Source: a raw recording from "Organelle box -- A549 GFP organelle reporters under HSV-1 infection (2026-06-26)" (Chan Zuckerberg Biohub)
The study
Live A549 human lung adenocarcinoma cells, each well carrying one GFP-tagged organelle marker, are filmed either uninfected or infected with mCherry-tagged herpes simplex virus 1 (HSV-1) at MOI 3, on a spinning-disk confocal.

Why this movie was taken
It is one of 9 uninfected control fields (well A5) for the G3BP1 marker, to be compared with 32 infected fields (wells B5, C5). It was not chosen for what it shows and may be uneventful. Top left: GFP-tagged G3BP1, a marker for stress granules, as a maximum projection that may not span the cells' whole depth. Top right: label-free phase, one plane. Bottom left: the virus's mCherry channel, one plane; no virus was added to this well. Bottom right: Hoechst (DNA), one plane. There are only 7 frames, at 0, 3, 6, 9, 12, 15 and 18 h after virus was added to the infected wells, so cells can move, divide or detach unseen between frames. 0.352 µm per pixel. Fluorescence is reduced in size, with gamma 0.7 and fixed contrast; the brightest parts can saturate. Bleaching, drift and focus are not corrected. Fields of one well may overlap and are not independent replicates.

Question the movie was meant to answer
Without virus, how do the distribution of G3BP1, the cells and their nuclei look over 18 h, and do they change?

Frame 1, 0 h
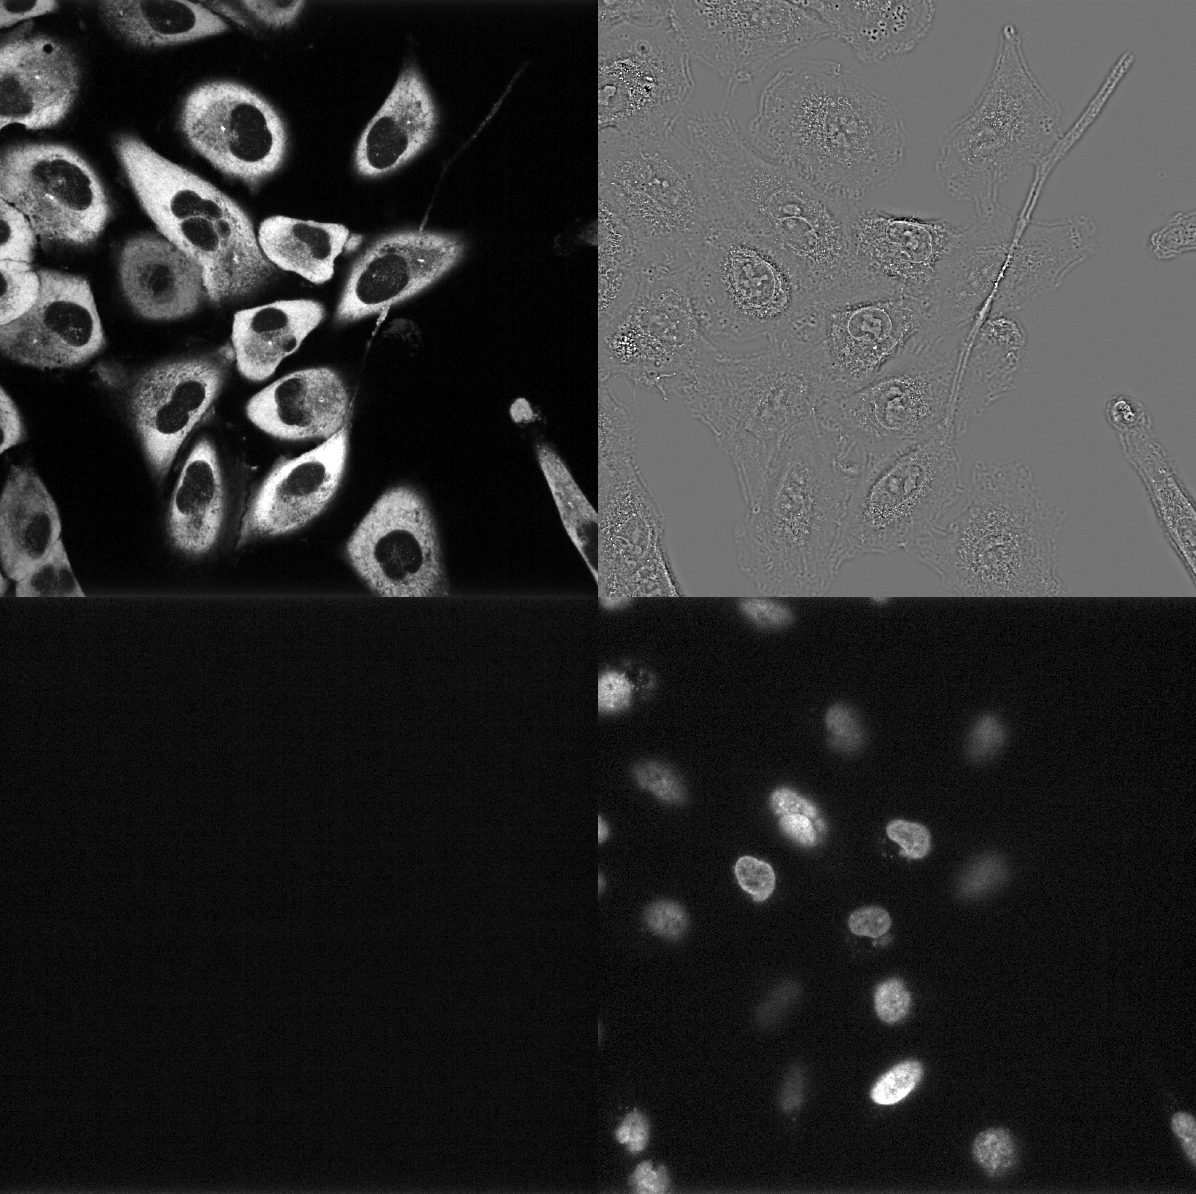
These A549 lung carcinoma cells carry GFP-tagged G3BP1, an RNA-binding protein that normally circulates through the cytoplasm with mRNA and ribosomal subunits. From other work, when stress stalls translation initiation, often through eIF2α phosphorylation, untranslated mRNA is released from polysomes and G3BP1 condenses with it into stress granules. Infection can trigger this through sensing of viral RNA by PKR, which HSV-1 counteracts. This well, without virus, shows what the reporter and cells do on their own over 18 h.

At 0 h the cells look largely unstressed: G3BP1 is spread through the cytoplasm and mostly excluded from nuclei, with no fields of scattered granules. Several cells hold one or two small bright foci beside the nucleus; these could be small condensates or local accumulation of the overexpressed protein, and G3BP1 alone cannot tell which. Expression differs between neighbours, as one dim cell in the cluster shows. The cells are spread and subconfluent, with room to migrate, and one very thin process containing G3BP1 crosses the group. Nuclei are interphase-like, but some are lobed, and one cell has several nuclear compartments, probably reflecting earlier faulty division in this aneuploid line. The mCherry channel is dark, as expected without virus.

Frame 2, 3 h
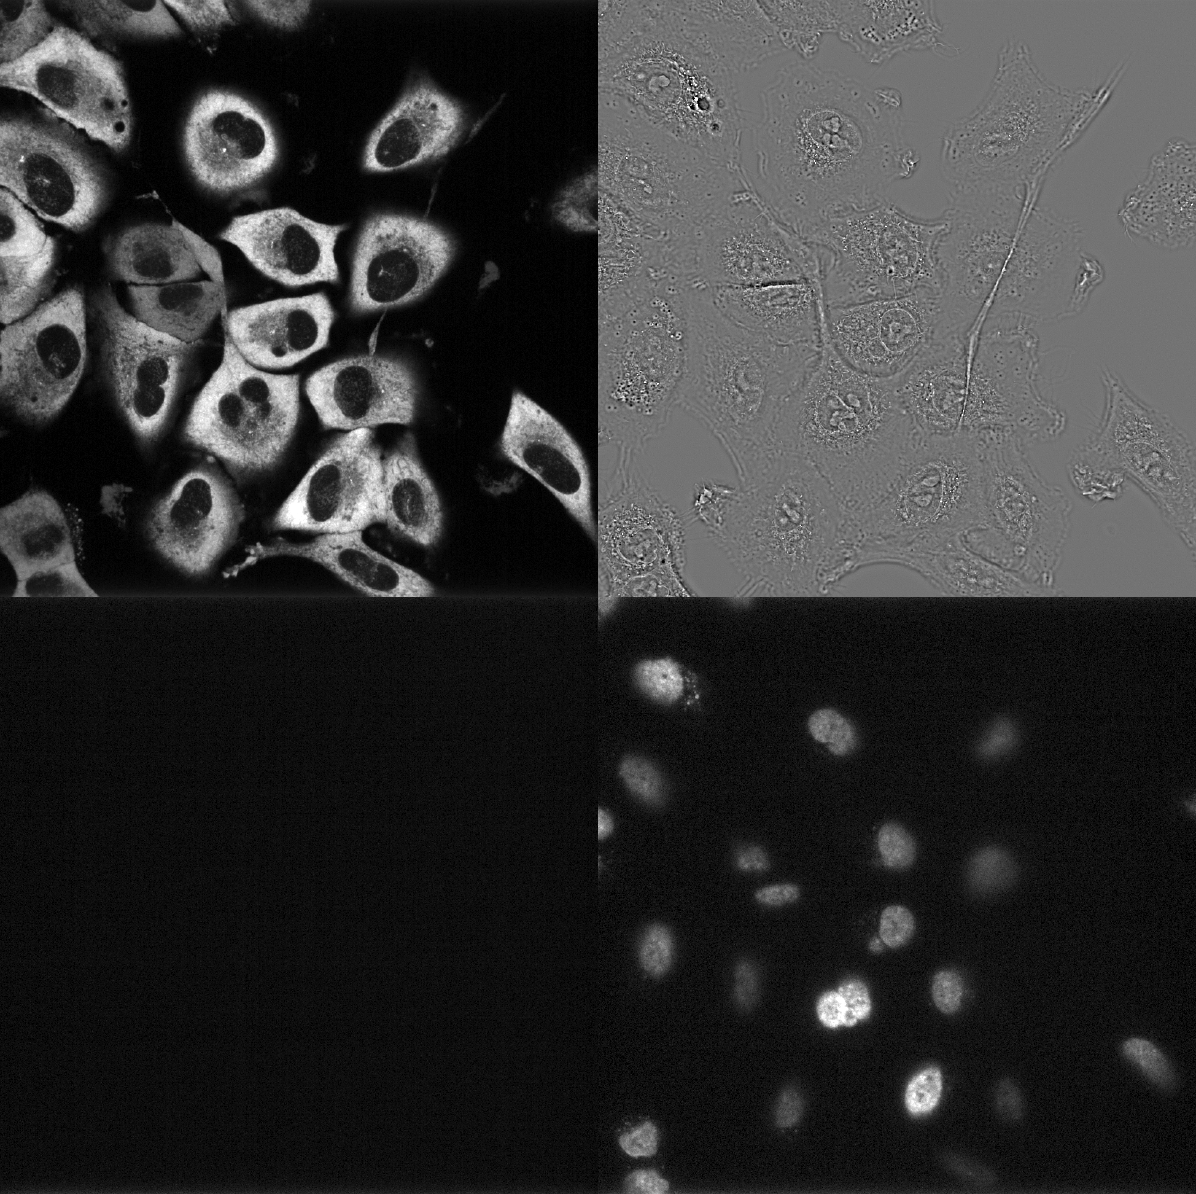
The culture is migrating and proliferating, with no sign of a stress response. The dim cell has probably divided between frames: two similarly dim cells now sit in its place, with a straight border between them and a smaller nucleus in each. Their matching reporter levels fit cytoplasm shared by sisters, though mitosis itself was not caught.

The cell with several nuclear compartments has apparently crawled past this pair, its nucleus moving about 70 µm in 3 h. It trails a thin G3BP1-containing tail back toward its former position, as expected when the rear detaches more slowly than the front advances. Its odd nucleus is therefore compatible with vigorous motility. The spindle-shaped cell at the group's edge has also broadened.

G3BP1 remains diffuse and cytoplasmic through this remodelling. Several cells still have only one or a few juxtanuclear foci, so these look like a baseline feature rather than a spreading stress-granule response. The mCherry channel stays dark.

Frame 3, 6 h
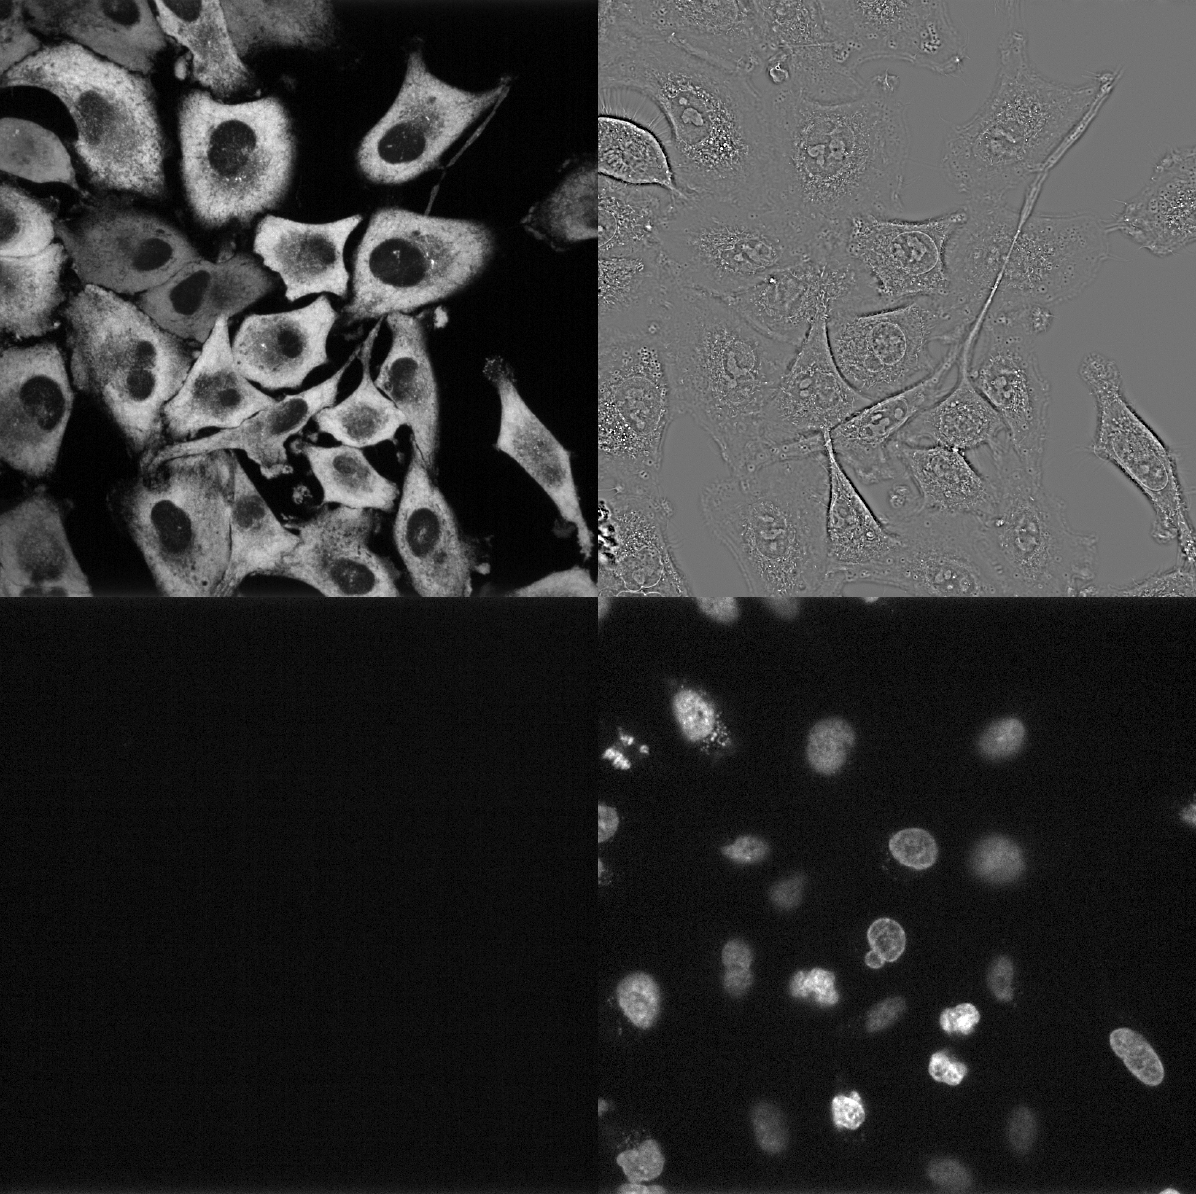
The culture is still dividing without a stress-granule response. Four small, angular cells with compact, strongly Hoechst-stained, lobed nuclei now occupy the centre of the group, where at 3 h there were two strongly stained nuclei, one of them in the cell with several compartments. The four together hold about as much Hoechst signal as those two, so the likeliest reading is that both divided and their daughters are re-spreading in early G1, though lineage across the 3 h gap is inferred. If so, the odd nucleus did not prevent division. All four daughter nuclei are lobed, although one mother nucleus was smooth, so lobing here probably reflects envelopes re-forming around compact chromatin more than inheritance. A neighbour keeps a micronucleus beside its main nucleus.

At the group's edge, a rounded cell on retraction fibres has G3BP1 throughout and bright, scattered chromatin clumps. This fits mitosis after nuclear-envelope breakdown, possibly with misaligned chromosomes; early apoptosis is less likely but possible.

The dim pair and most other cells look broader, partly because thin margins, already spread in phase, now register better in the G3BP1 projection. The pair's matched dimness, not its spreading, is what supports sisterhood. G3BP1 stays diffuse, with a few juxtanuclear foci, including small clusters in two large cells. mCherry remains dark.

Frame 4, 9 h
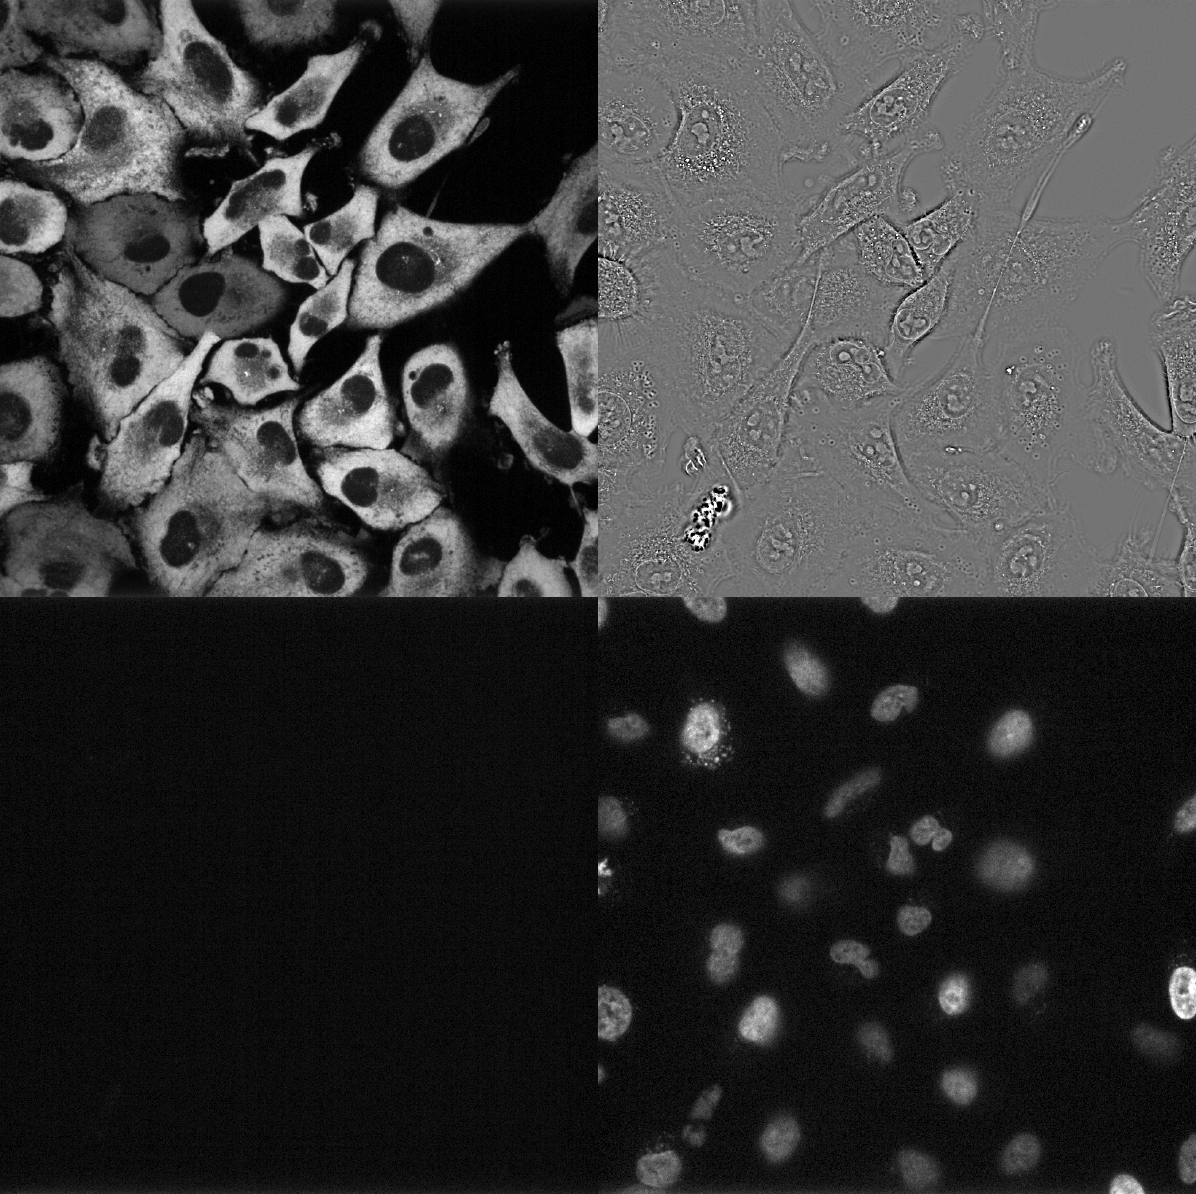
The proliferative wave continues without a stress-granule response. Three of the four compact cells can be recognised by their strong Hoechst stain; they have spread, and their nuclei are rounder, with dimmer, less clumped chromatin. The fourth cannot be followed with confidence. G3BP1 is now clearly excluded from the three nuclei, where the boundary was vague at 6 h. This supports the early G1 reading: chromatin is decondensing behind a restored envelope.

Above them, three larger cells have been replaced by six smaller, angular ones with smaller nuclei and roughly halved Hoechst signal in each, so probably all three divided unseen. The cell that had a micronucleus apparently left one daughter with a fragmented nucleus; in other work micronucleated cells often yield daughters with further micronuclei (PMC2851613). The rounded cell at the edge is gone, and a spread cell with a lobed nucleus lies nearby; if it is the same cell or its daughter, mitosis is favoured over apoptosis. Another cell at that edge has rounded up with clumped chromatin.

A refractile clump now rests over the monolayer, holding two faint Hoechst-stained bodies but no G3BP1: probably remains of a dead cell, origin unseen.

The large cell beside the new daughters keeps its juxtanuclear foci, while G3BP1 elsewhere stays diffuse, so division alone has not provoked widespread granules. mCherry remains dark.

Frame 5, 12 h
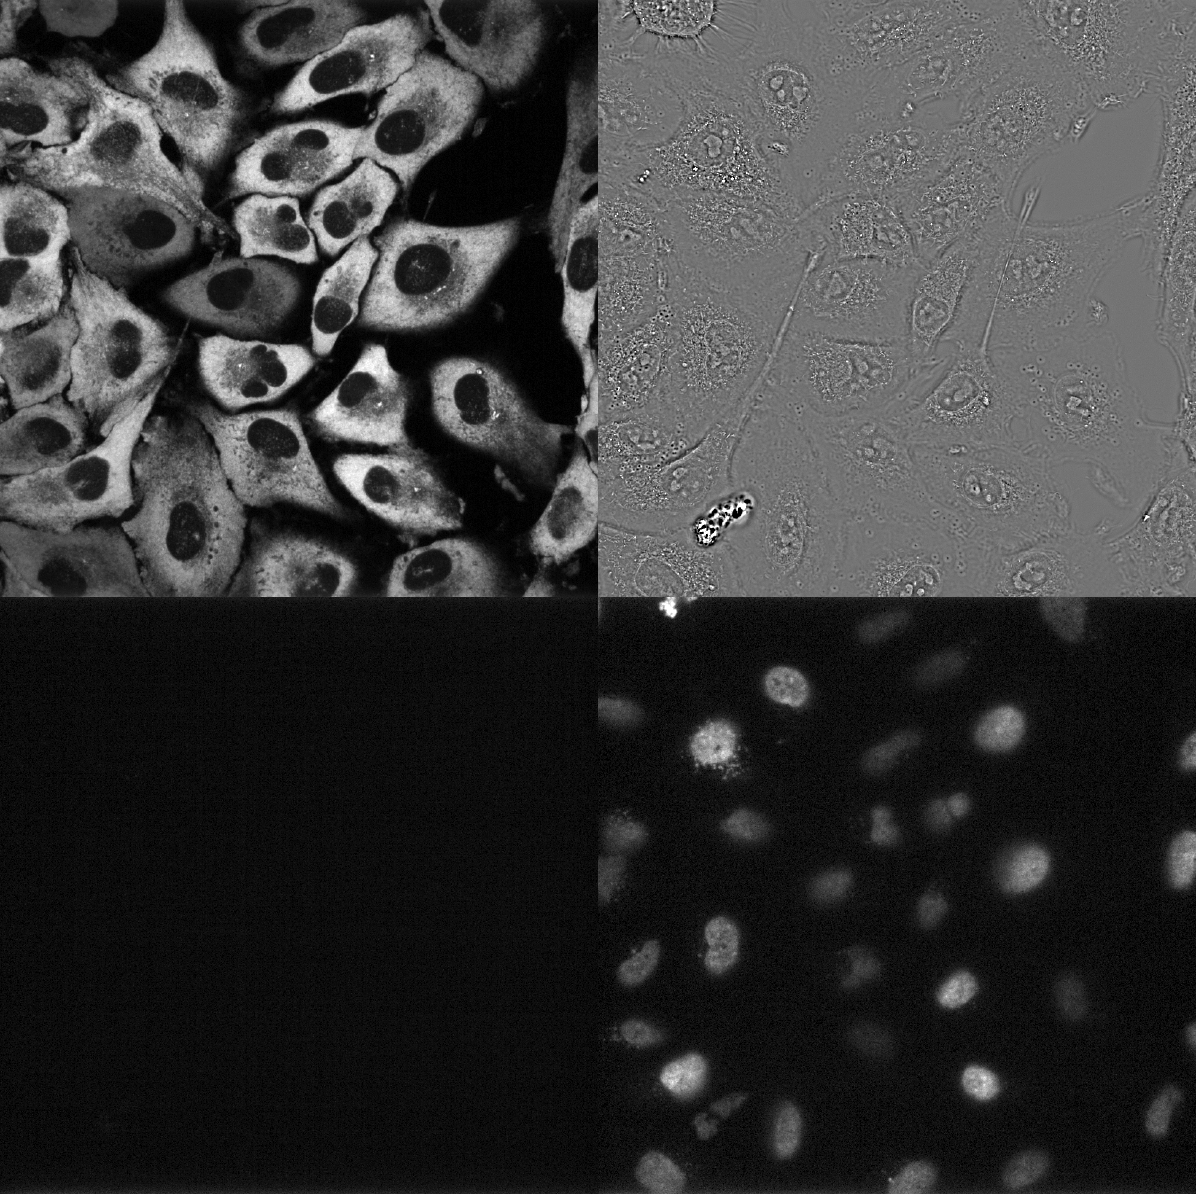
The central cells have shifted from dividing to growing: the recent daughters stay as individual cells, flatten against one another and enlarge. The G3BP1-free nuclear areas of several look larger, as expected through G1, although their Hoechst outlines in one plane have barely changed. Irregular nuclei persist, but in particular cells. The daughter of the micronucleated cell, whose nucleus was in pieces at 9 h, now has a large multilobed nucleus and the same bright juxtanuclear focus, and two angular cells above it have lobed or divided nuclei. The three traceable daughters of the earlier, compact group keep largely rounded nuclei, at most indented.

At the group's edge, a cell has extended a broad lamella into open space. The rounded cell at the opposite edge is gone and spread cells lie there; one was probably present already, others could be its daughters. Another cell, at the upper edge, has rounded on retraction fibres with intensely stained, clumped chromatin, either in mitosis or dying. The DNA-containing dead-cell remnant still rests on the monolayer.

A few more cells show one or several juxtanuclear G3BP1 foci, but the rest of the protein stays diffuse, unlike a widespread stress-granule response. Round G3BP1-free spaces in one large cell are probably vacuoles or lipid droplets. mCherry remains dark.

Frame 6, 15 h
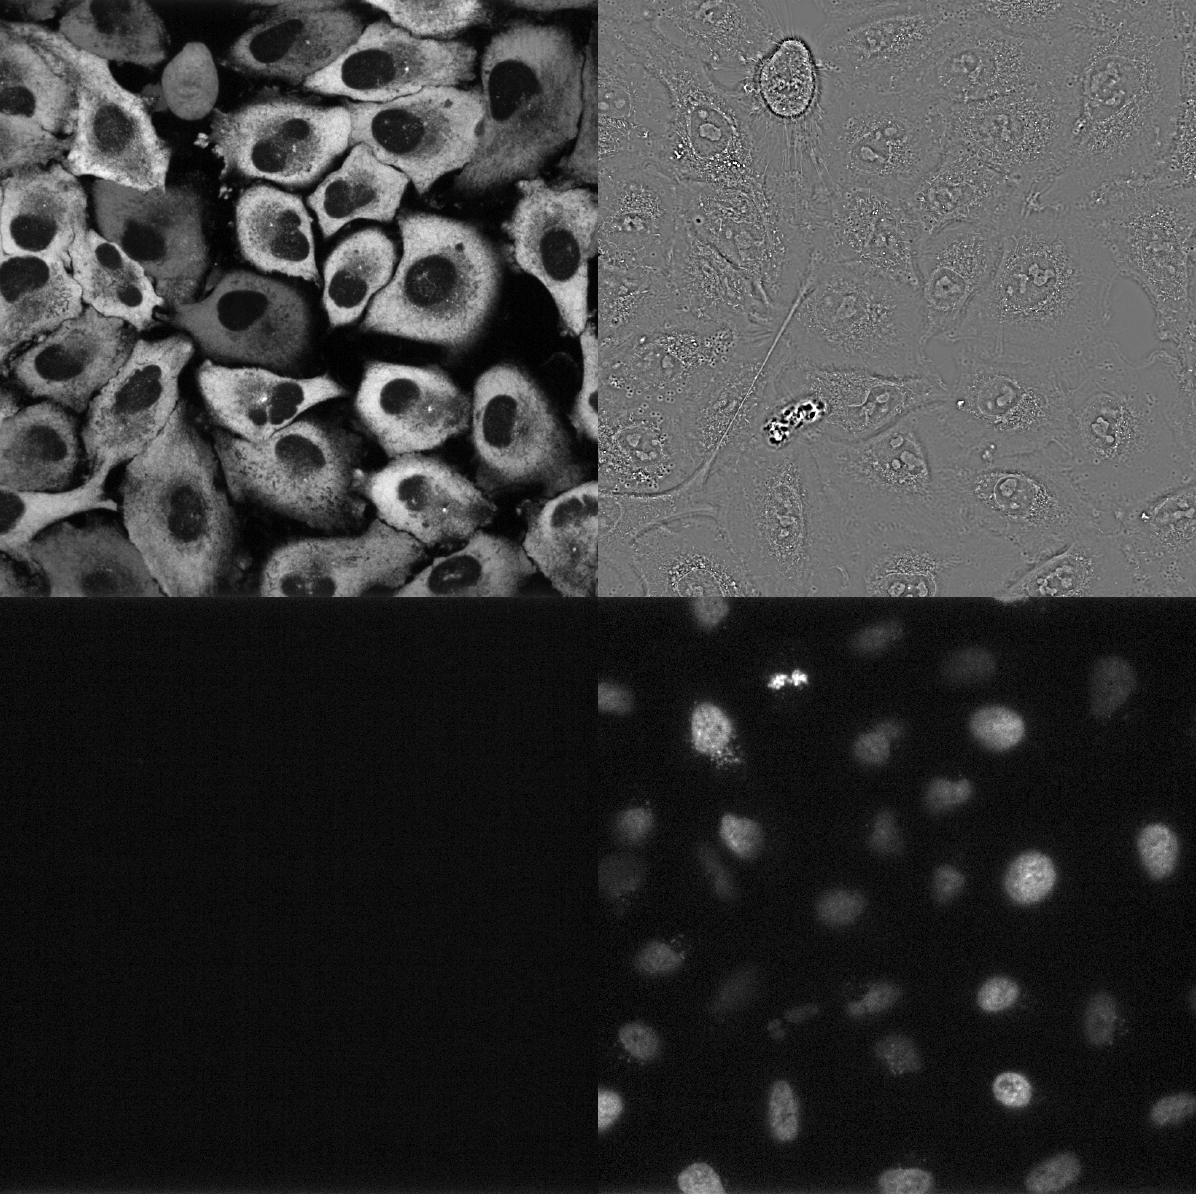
The culture is still cycling and filling its open space without a stress-granule response. One angular cell near the upper edge, with an intact, strongly stained nucleus at 12 h, has rounded on retraction fibres. Its chromatin is now two compact, very bright clumps, and G3BP1 fills the cell without a nuclear gap. This fits mitosis after envelope breakdown, perhaps anaphase, though apoptosis is not excluded. The earlier rounded cell is no longer there, and a spread cell lies nearby; its fate is uncertain.

Cells have advanced into the gap beside the large cell, which has withdrawn its pointed extension and rounded its free margin. Lobed nuclei persist among the recent daughters, and a small cell with two separate nuclear gaps in G3BP1 now lies beside the dim pair; its origin is unclear. The dead-cell remnant has shifted by some 40–50 µm, so it is at most loosely attached.

Three central cells retain a bright juxtanuclear focus; in the multilobed one a focus has been present at each time point since before its mother's apparent division. The large cell's string of foci has faded to weaker puncta and a neighbour's has dimmed. Foci therefore differ in persistence: some last for hours, others fade, and they do not accumulate. mCherry remains dark.

